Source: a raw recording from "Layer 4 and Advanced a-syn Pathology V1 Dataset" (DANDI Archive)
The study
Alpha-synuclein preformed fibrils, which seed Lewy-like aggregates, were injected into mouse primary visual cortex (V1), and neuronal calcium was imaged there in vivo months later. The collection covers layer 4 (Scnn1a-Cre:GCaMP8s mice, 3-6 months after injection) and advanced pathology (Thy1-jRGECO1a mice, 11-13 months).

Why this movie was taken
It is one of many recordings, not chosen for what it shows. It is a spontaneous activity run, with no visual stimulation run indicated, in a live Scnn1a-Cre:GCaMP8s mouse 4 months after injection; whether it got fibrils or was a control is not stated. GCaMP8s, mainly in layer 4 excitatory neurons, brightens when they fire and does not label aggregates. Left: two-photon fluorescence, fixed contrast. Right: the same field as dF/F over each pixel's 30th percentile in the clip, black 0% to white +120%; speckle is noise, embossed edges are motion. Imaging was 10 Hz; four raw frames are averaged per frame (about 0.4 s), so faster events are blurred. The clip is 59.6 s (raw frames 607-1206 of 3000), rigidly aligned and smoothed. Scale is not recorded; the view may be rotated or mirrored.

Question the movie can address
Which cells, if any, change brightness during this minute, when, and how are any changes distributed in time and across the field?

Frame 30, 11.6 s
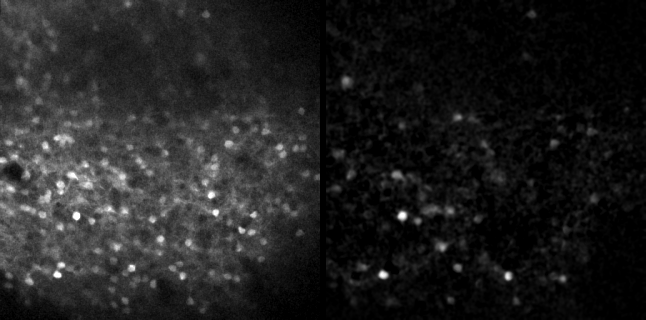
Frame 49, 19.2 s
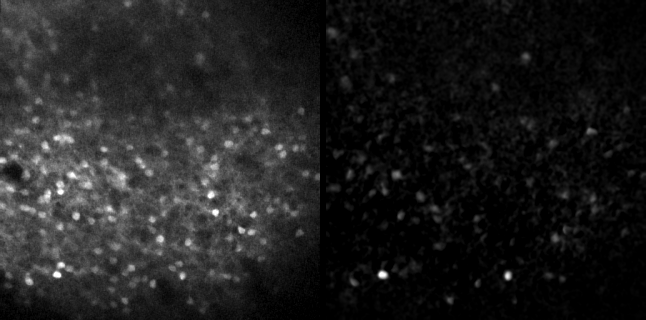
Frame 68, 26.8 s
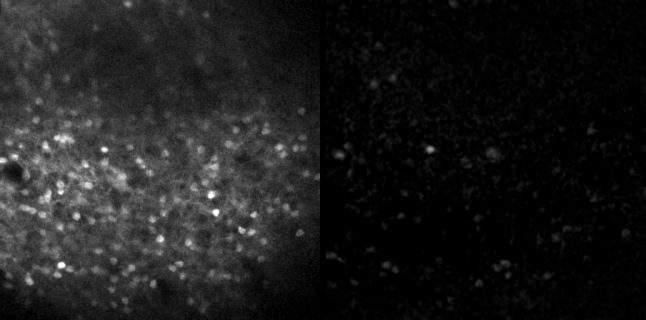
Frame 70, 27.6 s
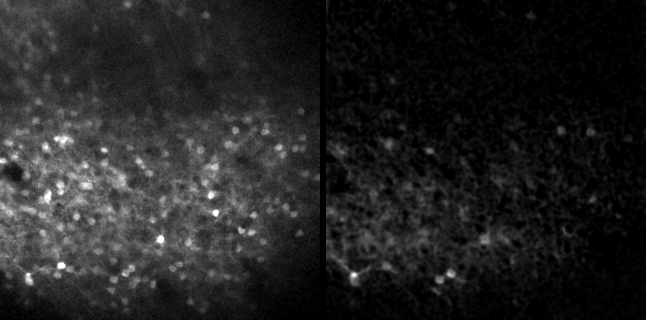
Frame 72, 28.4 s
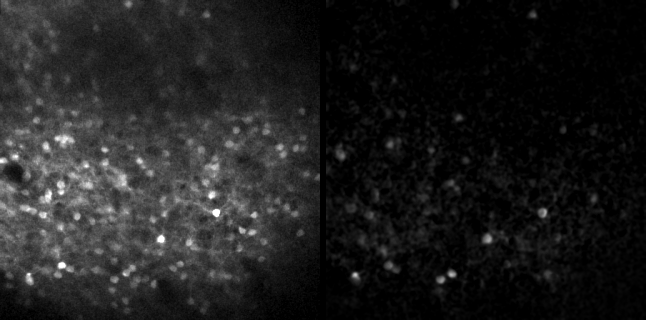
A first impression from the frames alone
The group of cells active at about 8-15 s reappears, with a changed leader, at about 55-59.6 s. Comparing the close-ups, the 'deeper vessel-side neuron' that is intense from 55.2 s sits where the second member of the adjacent pair was at 8.4-10.0 s, an identity the notes missed. The far-margin neuron is intense with it in both episodes. An elongated signal beside the pair and a soma between the pair and the margin are visible at 10.0-13.6 s and again at 57.6-59.6 s in the same relative positions, and the other far-margin neuron reappears by 59.6 s. About six elements therefore return together roughly 45 s later. The pair's balance reverses: its first member outlasts the second early on, but late the second dominates while the first is only faint. Recurring spontaneous ensembles are known in mouse V1. A slowly developing, several-second ensemble in layer 4 with exchangeable leaders would be worth testing. Tissue is unsteady near both onsets, so an arousal or locomotion-linked ensemble, or a repeated focal plane, must be considered.

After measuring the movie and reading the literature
Same few neurons light up twice, loosely grouped
In one minute of spontaneous activity in mouse visual cortex, three of six picked-out signals lit up strongly at about 8-15 s and again at about 55 s, two came back weakly and one only in the last frame, but most active cells differed and this overlap is no more than chance or a shared brain state could give.

Several neurons in this layer 4-targeted field brighten strongly for seconds at a time. The first reader proposed that about six signals active at 8-15 s return at 55-59.6 s with a changed leader. Tests that allow for having picked the two windows by eye do not support a recurring group, and the tests of cause (running, pupil, axial reference, the full recording) cannot be run here.

The identity claim holds. The intense late neuron is the second member of the early pair: its footprint correlates 0.99 between episodes. But only three of six signals return fully: the pair's second member (1.22, then 1.34 dF/F), one far-margin neuron (1.09, then 1.01) and the soma between them (0.68, then 0.92). Two return weakly, the pair's first member (0.37) and the elongated signal (0.28). The sixth, the strongest early on at 1.68, appears only in the last frame at 0.46.

'Changed leader' needs rewording. Early, both pair members rise within one 0.4 s frame, so order is unresolved. What changes is which is brighter and longer, and display saturation hides the true peaks. Late, the soma rises first, at about 53.2 s, and the pair's second member and far-margin neuron at about 54.8 s. That far-margin neuron also fires near 1.6 s without the pair's second member.

In the windows chosen by eye, 3 of 179 cells are active in both, against 0.5 expected, with shift tests from p = 0.004 to 0.17 by threshold; nine are active only early and four only late. Scanning all distant window pairs gives p = 0.14 to 0.85 by threshold; population similarity gives p = 0.28; repeated onset pairs number 7 against 5.2 expected, p = 0.29. Zero of five other movies show recurrence. A planted three-cell group was never detected and a ten-cell group always was, so a small real group is not excluded.

A repeated focal plane is unlikely as the whole cause: background texture is scarcely shared between episodes (0.035, against 0.23 within one), and strong cells differ. Yet quiet-cell steps correlate 0.30 and texture components track the members better than shifted copies, so displacement may contribute. Arousal is untested: the record holds no behaviour.

Recurring spontaneous ensembles with rotating members are established in layer 2/3 of mouse visual cortex (PMC8376248). No source paper was found. Injection status is unknown, so nothing bears on alpha-synuclein. The safe reading is ordinary: real multi-second transients in a few active cells, partly repeated once.

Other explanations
1) Repeated focal plane/axial motion: as the whole cause about 0.07, as a contributor about 0.3. FOR: quiet-ROI step vectors at frames 20 and 139 correlate 0.30 (97.5th percentile 0.28); texture components fit all six members better than shifted copies (e.g. A 0.83 vs 95% 0.78, B 0.56 vs 0.50, D 0.94 vs 0.81, F 0.81 vs 0.59), also non-member X (0.77 vs 0.57); a texture component rises at frames 134-141. Slow activity can leak into texture. AGAINST: quiet-pixel similarity between episodes 0.035, within 0.23; most neighbours change by less than 0.25 in mixed directions (exceptions 0.39 and 0.47); B gains 130%; D is strong only early, X only late. No z-stack, so untestable directly.
2) Arousal, locomotion or whisking, about 0.3: field-wide neuropil rise near 50-56 s; no behaviour in the record.
3) Chance overlap of active cells, about 0.45: supported by all selection-corrected tests, with low power.
4) True recurring ensemble with variable dominant member, about 0.15.
5) Mistaken identity, under 0.05: rejected for A, B, C, E, F by patch matching.
6) Processing: 4-frame averaging hides order below 0.4 s, and clipping hides true peak ratios, so 'leader' could be a product of these. The 59.6 s excerpt truncates the second episode, so D's return and the late duration are unknown. Two episodes in one excerpt, picked after viewing, can create an apparent recurrence. The dF/F baseline does not explain it: traces came from the left panel. No projection was used.

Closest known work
Nearest: PMC8376248 (passages opened; Long-term stability of cortical ensembles): spontaneous and evoked ensembles recur in awake mouse visual cortex; some keep core cells for weeks while other members rotate. Same: partial re-use of members in spontaneous activity. Different: layer 2/3, many sessions, statistically defined ensembles, mice on a wheel. Left as new: only that a layer 4-targeted field shows partial re-use once, without significance.
PMC8643497 (passages opened): fibril-seeded mice show more spontaneous activity in layer 2/3 somatosensory cortex, and higher pairwise correlation only during whisking. Different area, layer and injection site.
PMC7318612 (passages opened): axial motion causes intensity artefacts in V1, large for boutons and relatively small for somata of about 10 µm.
PMC6737089 (abstract only): avalanches in layers 4 and 2/3 of mouse auditory cortex.
PMC4338011 (abstract only): spontaneous V1 ensemble patterns, awake and anaesthetised.

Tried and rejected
Population-vector, overlap and onset-pair tests: none above surrogates. Planted-group control shows low power below about ten cells, so a null is not proof of absence. The broad resemblance between episodes was inflated by the six members: 0.42 for all ROIs, 0.17 without them. Difference images against the middle period share a baseline, so were not used as evidence. Texture regression fits shifted traces at medians of 0.32-0.67 for members, so a high fit alone was not taken as axial motion. Registering same-mouse movies failed (first attempt errored). No duplicate frames: minimum frame difference 5.3 grey levels; residual lateral shift at most 0.5 px.

